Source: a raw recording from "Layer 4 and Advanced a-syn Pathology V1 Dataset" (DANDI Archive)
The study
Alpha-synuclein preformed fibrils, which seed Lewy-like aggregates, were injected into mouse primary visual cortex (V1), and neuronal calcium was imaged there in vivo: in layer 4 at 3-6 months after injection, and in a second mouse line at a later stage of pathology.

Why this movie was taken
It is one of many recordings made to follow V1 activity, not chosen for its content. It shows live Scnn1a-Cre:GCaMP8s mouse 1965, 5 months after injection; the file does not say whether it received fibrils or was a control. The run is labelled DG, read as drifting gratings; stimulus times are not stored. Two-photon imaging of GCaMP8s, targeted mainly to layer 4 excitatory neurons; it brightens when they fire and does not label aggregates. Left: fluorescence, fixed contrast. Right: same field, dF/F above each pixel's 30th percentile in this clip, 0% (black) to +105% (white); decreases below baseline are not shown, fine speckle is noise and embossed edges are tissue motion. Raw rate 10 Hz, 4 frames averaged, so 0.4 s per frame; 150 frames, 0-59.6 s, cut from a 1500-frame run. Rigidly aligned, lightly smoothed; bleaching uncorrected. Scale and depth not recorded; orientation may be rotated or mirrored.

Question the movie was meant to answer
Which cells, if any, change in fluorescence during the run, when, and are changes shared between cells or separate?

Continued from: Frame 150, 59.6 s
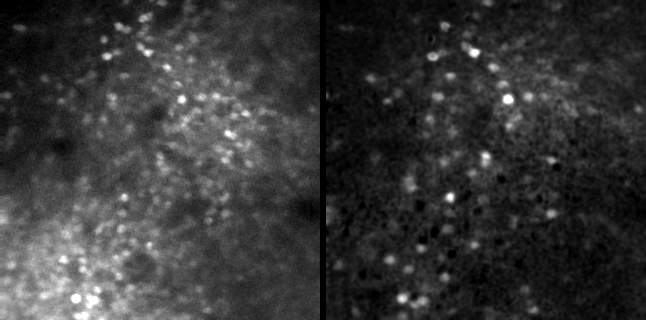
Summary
Layer 4 excitatory neurons, the main labelled population in this field of mouse V1, normally relay thalamic visual input and excite one another. GCaMP8s reports the calcium that enters as they fire. Over 59.6 s the network stayed sparse, with active cells replacing one another. Half a dozen scattered somata were active at 0.0 s. A top group fired at 4.0 s, rose again near 8 s and quieted by about 10.4 s; one of its cells burst at 12.0-13.6 s. A mainly lower group joined from 13.2 s, followed by top neurons at 18.0 s. Deep lulls near 21.6, 28.8 and 40.8 s each gave way to a partly different active set, with the diffuse background sinking and returning alongside. Two top neurons co-fired at 42.8 s, 46.4 s and by 50.0 s. The imaging plane shifted near 36.4 s and again, lastingly, at about 47 s, so some later cells may have come into view rather than begun to fire. About twenty cells brightened at 57.6 s, and the clip ends with strong bursts.

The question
The movie answers this partly. Many neurons changed, mostly for one to several seconds and each with its own course. The best evidence is the top burster from 12.0 s, the lower neuron climbing at 42.0-43.2 s and the central cell from 57.6 s. The changes were not fully independent. Onsets clustered more than chance predicts, even when the frames with most tissue change are left out, and the largest cluster held 21 of 134 tracked cells. The background also moved across the whole field, from about -15 to +22%. It often stepped within 0.4 s, by unequal amounts in different regions, and followed the number of active cells. Shared neuropil activity explains this better than slow brightness drift, although focus contributes around 36-41 s and after 47 s. Neither gratings, arousal nor pathology can be assigned as the cause.

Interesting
1. Two top neurons rose together at 42.8, 46.4 and by 50.0 s, and the upper one faded first after 42.8 and 50.0 s. They are not the 4.0 s pair, and the lower one had burst at 18.0 s with another neighbour. They may share input but differ in adaptation, inhibition or calcium clearance. Confidence is good for co-activity and low for cause. Test across all 1500 frames against shuffled timing, then use paired recordings or single-cell photostimulation.

2. Thin processes beside bursting cells faded before the somata, as at 12.4-12.8 s and 30.0-30.4 s. They are probably dendrites whose high surface-to-volume ratio speeds calcium clearance. Confidence is moderate, because movement out of focus could mimic this. Test with faster imaging, a structural label and volumetric tracing.

3. Background and recruitment rose and fell together, as at 13.2, 22.8 and 46.0-46.4 s. In mouse V1, neuropil responds to gratings and fluctuates coherently over at least 200 um [PMC5519560], so grating trials, arousal or movement could each drive this. Confidence is moderate for a shared signal and low for its source. Test with stimulus times, pupil and running records, and a calcium-independent reference fluorophore.

